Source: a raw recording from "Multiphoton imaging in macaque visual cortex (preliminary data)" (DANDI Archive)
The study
Visual cortex (V1/V2) of living pig-tailed macaques was labelled with the calcium indicator GCaMP6s by a viral vector and imaged with two- or three-photon microscopy at several depths while gratings were shown. The authors call the data preliminary.

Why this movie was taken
It is one of several recordings collected to measure visual responses to gratings of varied direction and spatial frequency. It shows one plane 400 µm deep in male macaque 132, 4 years old, by two-photon imaging at 920 nm. The single grey panel is GCaMP6s fluorescence (AAV(PHP.eB)-CAG-GCaMP6s), brighter when calcium rises in cells and their processes; fine flickering grain is noise. A grating appears for 2 s about every 3.8 s throughout (12 directions, 5 spatial frequencies, 0.06 to 0.96, unit unstated), but the onset and identity of each are unknown. The clip covers 0 to 59 s in 201 frames, about 0.3 s apart, on an estimated clock; it is an excerpt (raw frames 10626-11031 of 12330). Two raw frames are averaged per frame, with smoothing and a three-frame running mean, so fast changes are blurred. Contrast is fixed; motion and bleaching are uncorrected. The scan was resampled to a square; scale is not recorded, and orientation may be rotated or mirrored. The excerpt was not chosen for its content and may be uneventful.

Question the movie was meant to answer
Does fluorescence in this plane change while gratings are shown and, if so, where and when?

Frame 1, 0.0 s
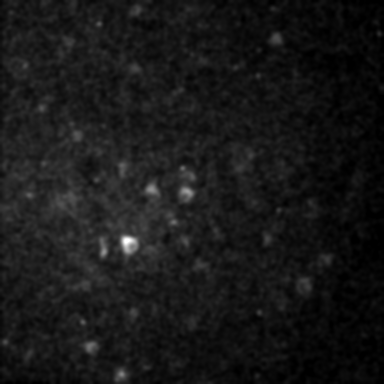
The cells in this plane are neurons of macaque visual cortex, 400 µm down, probably in layer 2/3, together with the neuropil of dendrites and axons that connects them. In V1 and V2, many neurons fire best to a grating of a particular direction and spatial frequency. Each burst of spikes opens voltage-gated calcium channels, and GCaMP6s brightens as it binds the incoming calcium, then dims over a second or more as calcium is cleared and the sensor lets go. A new grating every 3.8 s should therefore recruit different small sets of cells, if the labelled ones are tuned and healthy.

At this moment a sparse set of somata stands out from a dim neuropil. The brightest has a ring-like body around a darker centre, as expected when GCaMP fills the cytoplasm but is kept out of the nucleus. A narrow, elongated profile beside it may be a process or the edge of another cell, and two moderately bright somata lie nearby, one tapering like a pyramidal cell. CAG is not neuron-specific, so some labelled cells could be glia. One frame cannot separate high calcium from heavy expression; only rises and falls from here on can show which cells are active.

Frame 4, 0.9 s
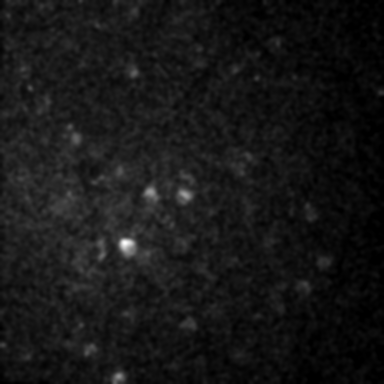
The tissue most likely moved slightly through the focal plane over this second, so there is no clear sign of neurons responding to a grating. The brightest cell loses its dark nuclear centre and becomes a filled body, as expected if the plane slid from the level of the nucleus into the cytoplasm above or below it. Calcium entry alone would more likely brighten the cytoplasmic ring and leave the nucleus dark.

Other cells change in both directions as the whole field drifts a little the same way. A soma far from the bright group fades steadily, the narrow profile beside the brightest cell dims, and a faint soma in another part of the field emerges. Breathing, pulse or slow brain movement could all do this. Falling calcium may add to the fading, since GCaMP6s dims on this timescale, but the two cannot be separated here. The two moderately bright somata hold nearly steady, and the neuropil shows no coordinated rise.

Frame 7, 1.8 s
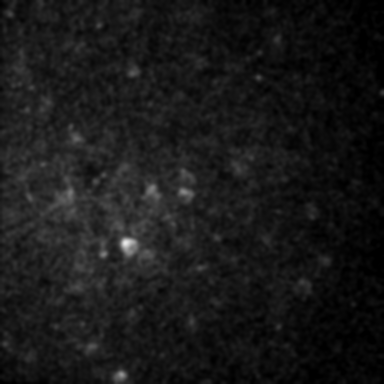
The plane still seems to be sliding through the tissue, but part of the neuropil now gives a first candidate for a calcium rise. On the side of the field with the brighter neuropil, a diffuse patch sharpens steadily over 0.9 s into what looks like a cell body with fine processes, one running outward as a faint streak. The neuropil around it brightens too, by about 15%. If this is a response to a grating, calcium entering dendrites and axons would brighten the patch and its surroundings together. The branched shape would also fit an astrocyte, or simply a cell coming into focus.

Focus certainly contributes, because neighbours change shape at the same time. The two moderately bright somata dim and shrink, the narrow profile beside the brightest cell reduces to a spot at one end, and a faint ring-like soma appears on that cell's other side. Movement could therefore explain the patch's new outline, but less easily the regional rise, while most somata dim or hold steady. The brightest cell itself changes little. A fall of patch and neuropil together over the next second or two would favour calcium.

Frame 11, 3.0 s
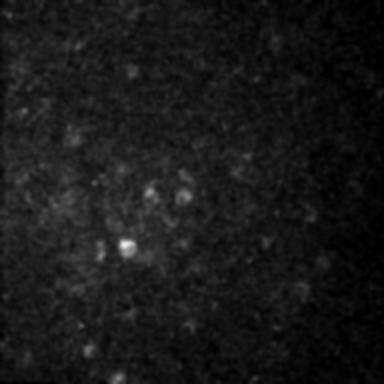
The candidate response fades, and the surrounding neuropil fades with it, so a small calcium rise and fall is likely even though the tissue also moves. The branched patch is brightest near 2.1 s and ends as a diffuse patch by 3.0 s, without its sharp body or streak-like process. The neuropil around it, raised by about 15 to 20% over its level at 0.6 s, levels off near 2.4 s and then dims slightly. GCaMP6s decay could account for the shared dimming. Decay alone should leave the outline intact, so focus probably accounts for the lost shape.

Of the two moderately bright somata, one rounds into a ring with a darker centre and the other becomes an arch, as expected when the plane cuts closer to their unlabelled nuclei. The narrow profile regains its length, while the faint soma on the brightest cell's other side fades, partly undoing the earlier change. A back-and-forth movement such as breathing would fit, though one reversal cannot establish a rhythm.

A grating must have been on for part of these first 3 s. A weak neuropil rise is the only candidate response, and no soma clearly joins it.

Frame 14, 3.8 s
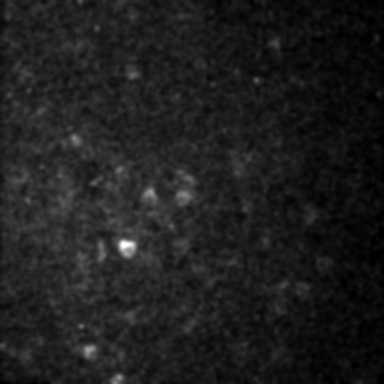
The neuropil begins a second and steeper rise, and one soma brightens with it, so calcium is probably entering both processes and a cell body. The field is still dim at 3.2 s, then brightens by about a fifth by 3.8 s, and the rise is still under way. A soma near the edge of the field, away from the bright group, brightens strongly over the same 0.8 s while staying compact, which fits a spiking neuron better than a uniform change in light.

Small shifts in focus still explain much of the rest. The branched patch remains diffuse, while a separate compact soma near it sharpens. The ring-shaped soma fills in, its arch-shaped partner looks more tapered, and the narrow profile beside the brightest cell changes little. A pair of faint somata across the field blurs into the neuropil.

The brightest cell brightens only slightly, which suggests heavy GCaMP expression or steadily high calcium rather than a large stimulus-locked transient. The new rise starts after about one full stimulus cycle, including roughly 2 s of grating. Most labelled somata do not yet join; this grating may not suit them, or their responses may be too small to see through noise and movement.

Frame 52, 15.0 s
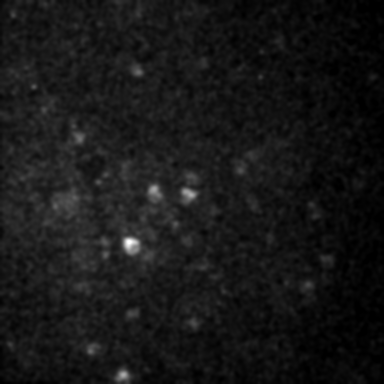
The neuropil has brightened three times since 3.8 s, and several somata took part, so calcium is probably entering dendrites, axons and cell bodies together. The rises peak near 5.3, 9.7 and 13.6 s, close to one grating cycle apart. Each spreads through the brighter neuropil and then fades within about 2 s, a time course GCaMP6s can follow.

The first two rises are the stronger, and different somata join them. A soma far from the bright group and one near the field's edge brighten near 5 s. Near 9.7 s the two moderately bright somata and the edge soma brighten, the non-tapered one of the pair roughly doubling while the far soma hardly changes. This is what tuned neurons would do if the two gratings differed.

The third rise is weaker in the somata. In it, the branched patch becomes a slanted, process-like streak with a bright spot, strongest near 13.6 to 14.2 s and dim again by 15.0 s. Motion contributes: the tapered soma rounds up, and the faint soma beside the brightest cell comes and goes. It can shape single outlines, but less easily the repeated regional rise. Without grating onsets, a visual response is probable rather than proven.

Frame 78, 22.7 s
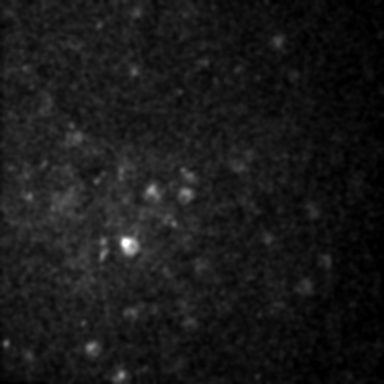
The neuropil brightens twice more, near 17.4 and 21.2 s, which strengthens the case for calcium entering local dendrites and axons about once per grating cycle. The first rise is weak, and the patch brightens only modestly. In the second, the patch is dim at 19.8 s, sharpens into the slanted streak by 20.4 s, peaks near 21.2 s and is diffuse again by 22.7 s, and the surrounding neuropil rises and falls with it. The tapered soma hardly follows, and its partner brightens a little. This would fit synaptic input and spikes driving calcium into local processes, with a rise and decay of roughly 1.5 s each that GCaMP6s could report.

These two peaks and the one before, near 13.6 s, lie about 3.8 s apart. Such regular spacing favours the gratings as the cause, while the varying size would fit gratings that suit this tissue to different degrees. Without onsets it remains an inference.

Focus still shifts: the brightest cell fills in near the later peak and the tapered soma becomes an arch, so motion may shape the streak. Compared with 15.0 s, the tapered soma's partner is slightly dimmer and a distant soma has emerged, probably from slow drift.

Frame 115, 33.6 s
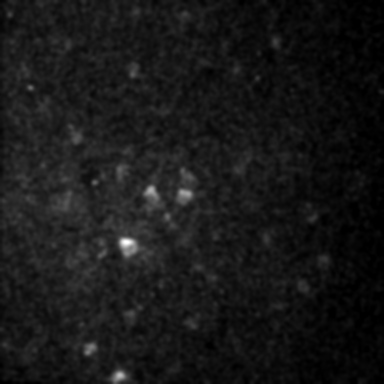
The neuropil brightens three more times, near 24.8, 28.3 and 32.2 s, and somata clearly join the first two, so calcium is probably entering cell bodies as well as dendrites and axons. The rise at 24.8 s is the broadest: the normally dim far side of the field brightens strongly with the rest, and the far soma seen near 5 s brightens again. At 28.3 s the far side responds much less, but the tapered soma's partner reaches its brightest level so far, two somata near the field's edge brighten with it, and a small bright piece of process appears. Changing combinations of cells from one grating to the next are expected of tuned visual cortex.

The third rise begins after 31.3 s and has largely faded by 33.6 s. The brightest soma, its tapered neighbour and that cell's partner brighten modestly, and the patch takes part without forming a sharp streak, so focus probably shaped the streak seen before. A small dark gap, perhaps a vessel or unlabelled cell, stays darker than its surroundings throughout.

The peaks are again close to one grating cycle apart. Since 22.7 s, the tapered soma's partner has become wedge-shaped and the narrow profile fainter, consistent with continued focal drift.

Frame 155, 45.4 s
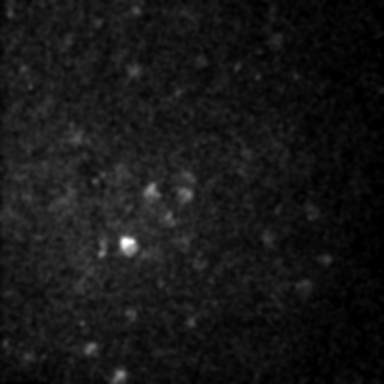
The neuropil keeps rising and falling, but where it brightens changes, which suggests that different inputs are being driven. The brighter neuropil and its patch peak near 36 s, weakly near 39.8 s and again near 43.4 s, roughly one grating cycle apart. In between, at about 38.1 s, the field brightens more evenly, the dim side as much as the usual side. Neuropil tuned to another grating, a response to a grating ending or a spontaneous event could do this; because the rise is nearly even, stray light is also harder to exclude than for the other rises.

The last rise starts after 41.9 s, is strongest at 43.1 to 43.7 s and is dim again by 45.4 s. The tapered soma's partner brightens modestly with it, while the dark gap stays darker than its surroundings. The narrow profile beside the brightest cell loses its length during the rise and returns afterwards, a change of focus rather than light.

Away from this region, a short piece of process flashes at 36.9 s and again at 41.6 s, each time fading over about 2 s. Rapid brightening with slow decay would fit calcium in a single dendrite or axon, although focus could contribute.

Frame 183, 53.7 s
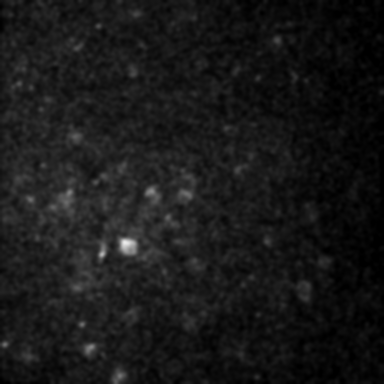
The neuropil goes through two more rises, near 47.5 and 51.0 s, and in the second several separate processes take part, which favours calcium entering many local dendrites and axons over one process crossing the focal plane. The first rise is at least as strong as the second: the slanted patch and the neuropil around it brighten from about 46.3 s and dim again by 49.0 s. The second is already under way by 49.9 s, strongest from about 50.4 to 51.3 s and dim by 52.8 to 53.1 s. The patch, an elongated segment below the narrow profile and two thin processes, one near the brightest cell, brighten and fade with it, while the dark gap stays darker than its surroundings.

These peaks continue the spacing of roughly one grating cycle. The whole field also sways back and forth about every 2.3 to 2.4 s, as breathing might do, but that rhythm is too fast to explain rises 3.5 to 4 s apart. At 53.7 s the patch and neuropil are starting to brighten again.

The somata add little to the neuropil: the tapered one and its partner brighten slightly near 47.5 s and hardly at all near 51 s, and their outlines change, which suggests that focus also shifted.

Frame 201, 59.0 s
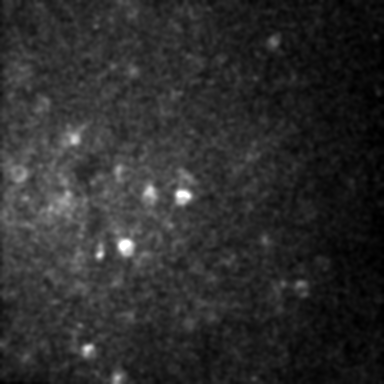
The neuropil enters its largest rise of the clip, and several somata brighten with it, so calcium is probably entering cell bodies as well as dendrites and axons. Before that, the rise begun at 53.7 s grows to a full neuropil event that peaks near 54.9 s and fades by 56.6 s, with little somatic response. The neuropil then brightens slightly by 57.5 s and steeply by 58.1 s, peaks near 58.7 s and is still bright at 59.0 s, while the dark gap remains darker than its surroundings.

The tapered soma's partner again gives a strong somatic response, brightening from about 57.2 s while largely keeping its capped shape. The compact soma near the patch more than doubles and shows a process, as expected if calcium rises in soma and process together. A ring-like soma also emerges, more clearly than in earlier rises. Focus still contributes: the narrow profile loses contrast during the rise and small spots disappear.

These last peaks are again about one grating cycle apart. Fluorescence therefore changes repeatedly, mainly in the neuropil but also in some somata, with grating-compatible timing. Without onsets, and with this decay unseen, a visual response remains probable, not proven.

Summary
The labelled network is macaque visual cortex, where spikes and synaptic input admit calcium to somata and fine processes, and GCaMP6s reports it with slow decay. After a weak rise near 2 s, the neuropil brightens about once per grating cycle, peaking near 5.3, 9.7, 13.6, 17.4, 21.2, 24.8, 28.3, 32.2, 36, 39.8 (weakly), 43.4, 47.5, 51.0, 54.9 and 58.7 s. The largest rises, at about 5, 10, 25, 28 and 59 s, also recruit somata, in changing combinations. One further rise, at 38.1 s, falls between these beats and covers the dim and bright sides of the field almost evenly. The slanted patch in the brighter neuropil, first seen as a branched structure near 2 s, takes part in every beat, with intervals of 3.5 to 4.1 s. Drifting focus explains many changes in the outlines of single cells.

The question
Largely answered. Fluorescence changes repeatedly, most strongly in the neuropil on the brighter side of the field and, at 5.3, 24.8 and 38.1 s, on the dim side too. Its main rhythm is about 3.75 s, close to the 3.8 s grating cycle, whereas the tissue sways about every 2.35 s, so rhythmic movement is a poor explanation. Most rises are far larger in the bright neuropil than at the dim edge and leave the dark gap darker than its surroundings, which uniform stray light would not do; the even rise at 38.1 s is the exception. A recording from the same animal at 350 µm also contains a rhythm near 3.75 s. Grating-driven activity is therefore probable. It is not proven, because onsets are missing and the clock was itself estimated from the stimulus rhythm, and tuning cannot be measured. Focus shifts still make small single-cell changes unreliable.

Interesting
1. The neuropil responds on nearly every cycle, the somata on only some. It may pool many differently tuned inputs, while each soma prefers few gratings; in mouse V1, neuropil responses to gratings are likewise more reliable than those of neighbouring somata (PMC5519560). I am fairly sure of the difference, less of its cause. Motion-corrected traces, with neuropil subtracted from somata and aligned to grating onsets, would test it.

2. Different rises recruit different cells and territory. The far soma brightens near 5 and 25 s but hardly near 10 or 28 s, the tapered soma's partner near 10, 25, 28 and 59 s but hardly near 5 s, and the compact soma near the patch most of all near 59 s. Tuned neurons, clustered by preference as primate V1 orientation maps are (PMC8055908), would do this; arousal or spontaneous events could add to it. I am fairly sure that the combinations differ, unsure why. Repeats of the same grating and pupil recordings would help.

3. The brightest cell stays bright throughout and varies by roughly a quarter, partly with neuropil rises and partly with the field's sideways shifts. Heavy GCaMP expression, chronically raised calcium or glial identity could explain its steady brightness; confidence is low. A short z-stack, a co-expressed calcium-insensitive marker and later staining for neuronal and glial markers would separate these.

